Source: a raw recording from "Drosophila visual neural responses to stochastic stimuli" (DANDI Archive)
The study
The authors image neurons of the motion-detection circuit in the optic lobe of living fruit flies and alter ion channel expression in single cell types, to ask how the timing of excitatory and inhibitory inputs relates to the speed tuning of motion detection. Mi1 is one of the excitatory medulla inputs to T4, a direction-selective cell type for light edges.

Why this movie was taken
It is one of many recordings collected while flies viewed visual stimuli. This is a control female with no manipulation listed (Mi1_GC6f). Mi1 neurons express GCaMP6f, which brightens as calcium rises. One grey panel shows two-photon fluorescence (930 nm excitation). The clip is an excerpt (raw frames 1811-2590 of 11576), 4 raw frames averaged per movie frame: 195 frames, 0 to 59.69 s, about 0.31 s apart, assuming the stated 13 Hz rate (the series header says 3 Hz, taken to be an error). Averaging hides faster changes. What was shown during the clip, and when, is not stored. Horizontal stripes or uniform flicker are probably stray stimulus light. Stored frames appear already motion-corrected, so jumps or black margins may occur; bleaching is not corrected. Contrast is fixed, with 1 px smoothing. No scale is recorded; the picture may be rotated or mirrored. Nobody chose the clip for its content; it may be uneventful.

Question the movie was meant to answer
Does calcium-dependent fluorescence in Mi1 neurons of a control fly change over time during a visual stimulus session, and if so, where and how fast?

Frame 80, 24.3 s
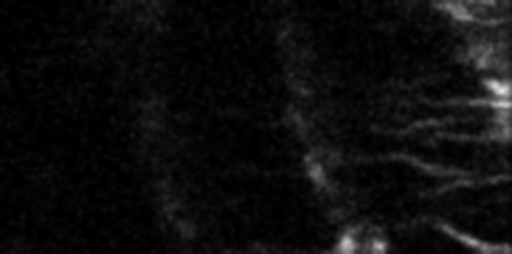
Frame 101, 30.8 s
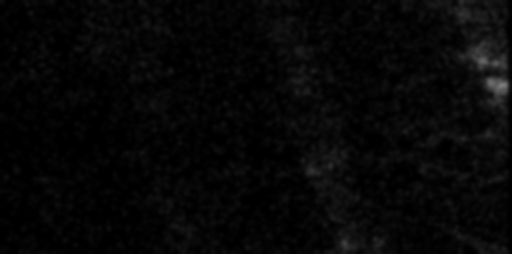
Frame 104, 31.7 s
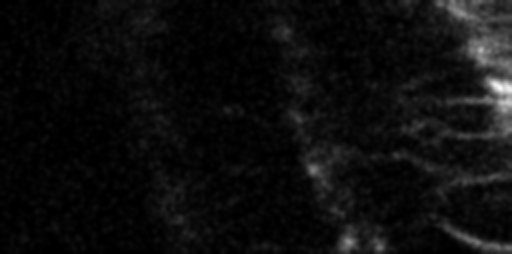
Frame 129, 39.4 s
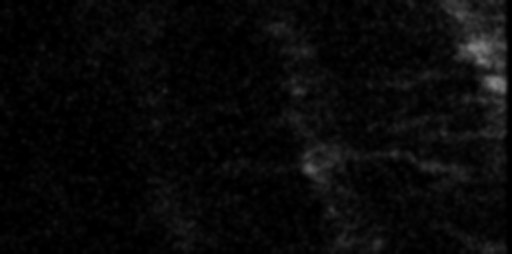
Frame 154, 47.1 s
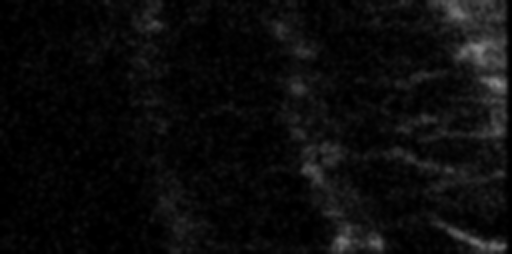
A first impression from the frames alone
Three groups of Mi1 cells may take turns in a fixed one-way order in each cycle of about 10 s. The frames show more than a two-way swap. The straight fibre leads near 23.4, 32.6 and 42.5 s. The lowest cell is prominent near 24-25, 35.7 and 45.8 s. The feeding fibre and lower swelling lead near 26, 37 and 47 s, and fades follow near 30.8, 39-41 and 49 s. The lowest cell therefore seems to follow the same cycle after 22 s, rather than the slower course given in the summary. Inference: a plane swinging smoothly up and down should show the order forward and then in reverse. A repeated one-way order needs either a sawtooth-like movement (slow drift, quick return) or a stimulus reaching columns in sequence. The anatomical order (top, bottom, middle) is not a simple sweep across columns. The last cycle is less clean: the lowest cell rises by 51.7 s, at or before the straight fibre.

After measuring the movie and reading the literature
Turn-taking in fly visual neurons is not fixed
Three groups of visual neurons in a fly brightened in the same order in three of six time windows, but not in the other three, and a slow rhythm of about ten seconds that also appears in other recordings is more simply explained by what the flies were shown, although that could not be tested.

Two tests that the claim needs could not be run: alignment to the stimulus, which was not stored, and matching frames to a depth stack. The whole recording was not available either; this clip is 60 s of about 890 s.

Mi1 neurons carry light-increment signals to the motion-detecting T4 cells, one per visual column. The first reader thought that three sets of Mi1 processes take turns in one order in each cycle of about 10 s. By onset, the order straight fibre, lowest cell, feeding fibre appears in 3 of 6 windows, all between 21 and 49 s (23.1, 23.4, 25.2; 31.7, 34.5, 36.0; 41.8, 45.5, 46.8 s). In the other three it fails: the lowest cell starts first at 4.3 s, only decays in the next window, and starts first again at 50.8 s. Around 49-53 s the order is locally reversed. The first delay varies from 0.3 s, one frame, to 3.7 s. Activity centroids also agree in 3 of 6 windows, but not the same three. The lowest cell has almost no 10 s component (R2 0.04).

One figure favours the claim: independent surrogates give this exact order in those three windows in 1.3% of cases. But groups and windows were chosen after viewing; allowing any three consecutive windows gives 16-20%, and 12 of 84 triples of structures here also keep one order. Excerpting could thus turn a chance run into an apparent rule. Averaging four raw frames limits onset timing to about 0.3 s but cannot create lags of seconds.

The slow rhythm itself is real in the stored frames: 5 of 5 control clips, including this one, exceed all 60 surrogates near 10 s, one of them weakly (R2 0.13); the Shaker-DN clip does not clearly. Parts of one apparent cell covary (r 0.94-0.97) while S and F do not (0.14-0.28), and fibre width is nearly constant, so calcium change is likelier than a moving plane. Against this, the lowest cell correlates with residual vertical shift (-0.52), and motion-correction margins fall at roughly 9-10 s spacing, though without significant rhythm (p 0.46) and without affecting the traces. Depth motion remains a minor possibility.

Stimulus drive is the likely cause but untested. Another clip (15982807) has two groups in constant order in 5 of 5 cycles, yet its groups together do not exceed surrogates, so ordered pairs may occur without a general sequence.

The source paper could not be opened. The nearest paper that I opened, PMC13211874, reports transient and sustained Mi1 calcium responses to light. Nothing new remains in the fixed order.

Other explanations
1) Imaging plane moving in depth, smooth or sawtooth (about 10% as main cause). The decisive test, matching frames to a z-stack, could not be run. Against: fibre centres stay within about 0.6 px and widths nearly constant across brightness quartiles (sigma 2.7-3.2 and 3.7-3.8 px); the black right margin, a trace of the earlier motion correction, is present in 8% of frames and has no 10.1 s component (R2 0.01; best 9.0 s), does not correlate with mean brightness (-0.06), and removing it leaves the rhythm unchanged. Residual in-plane shift also lacks the rhythm (R2 0.01, 0.06), but it is measured after correction and says little about true motion. For: lowest cell against residual y shift r -0.52, feeding fibre -0.27; straight fibre centre moves about 1.5 px between selected bright and dim windows; other clips show residual shift with some 10 s component (15982673 R2 0.15-0.19, 15982807 up to 0.21). None of these measures depth. 2) Stimulus sweeping columns in a fixed sequence (about 10%). For: 3 consecutive windows. Against: 3 failing windows, one local reversal, variable lag. 3) Chance for the order. Independent surrogates give exact S-L-F in windows 2-4 in 1.3%, which taken alone favours a real order; any repeated order there 6%; any three consecutive of six windows 16% (20% with time-shifted real traces); 12 of 84 triples of structures here share one order in those windows. As groups and windows were chosen after viewing, chance is adequate. 4) Spontaneous activity or retinal movement: not excluded, under 10%.

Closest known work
Nearest: PMC13211874 (opened at passages): Mi1 GCaMP6f responds to full-field light onset with a transient and a sustained plateau. Same cell and indicator; no ordered groups or slow cycle in the passages read. PMC6823504 (opened at passages): Mi1 voltage and glutamate imaging at about 13 Hz under full-field binary noise at 120 or 60 Hz; same cell and frame rate, different indicators, reports fast filters. PMC10103069 (opened at passages): retinal muscles shift receptive fields; a possible mechanism, no Mi1 sequence. PMC6079023 and PMC8371135, opened at passages: no match. Left as new: nothing for the fixed order. The loose 10 s rhythm was not found in print here, but its likely source is the stimulus, which was not available.

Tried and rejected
Correction: I had dismissed the black margin as not in cycle without measuring it. Its times (2.2-4.3, 11.1, 19.1, 28.6, 30.5, 39.1-40.6, 47.4 s) do look about 9-10 s apart, so I tested it: no significant component (p 0.46 by permutation, 0.67 against AR(1)); it is also a coarse measure, seen in only 8% of frames. In other clips some margins have permutation p below 0.05 near 10 s, none against AR(1). The earlier single-trace spectra were mostly not significant (straight fibre p 0.004 whole clip, 0.11 after 22 s; swelling 0.32 and 0.29); the rhythm becomes clear only over many regions together. Phase locking at 10.2 s does not exceed phase-randomised surrogates in the main movie, 15982673, 15982807, 15982910 or 15982382, where such surrogates preserve the rhythm itself. NMF parts and phase maps separate S, L and F on average, but per-cycle order depends on where the cycle is cut.

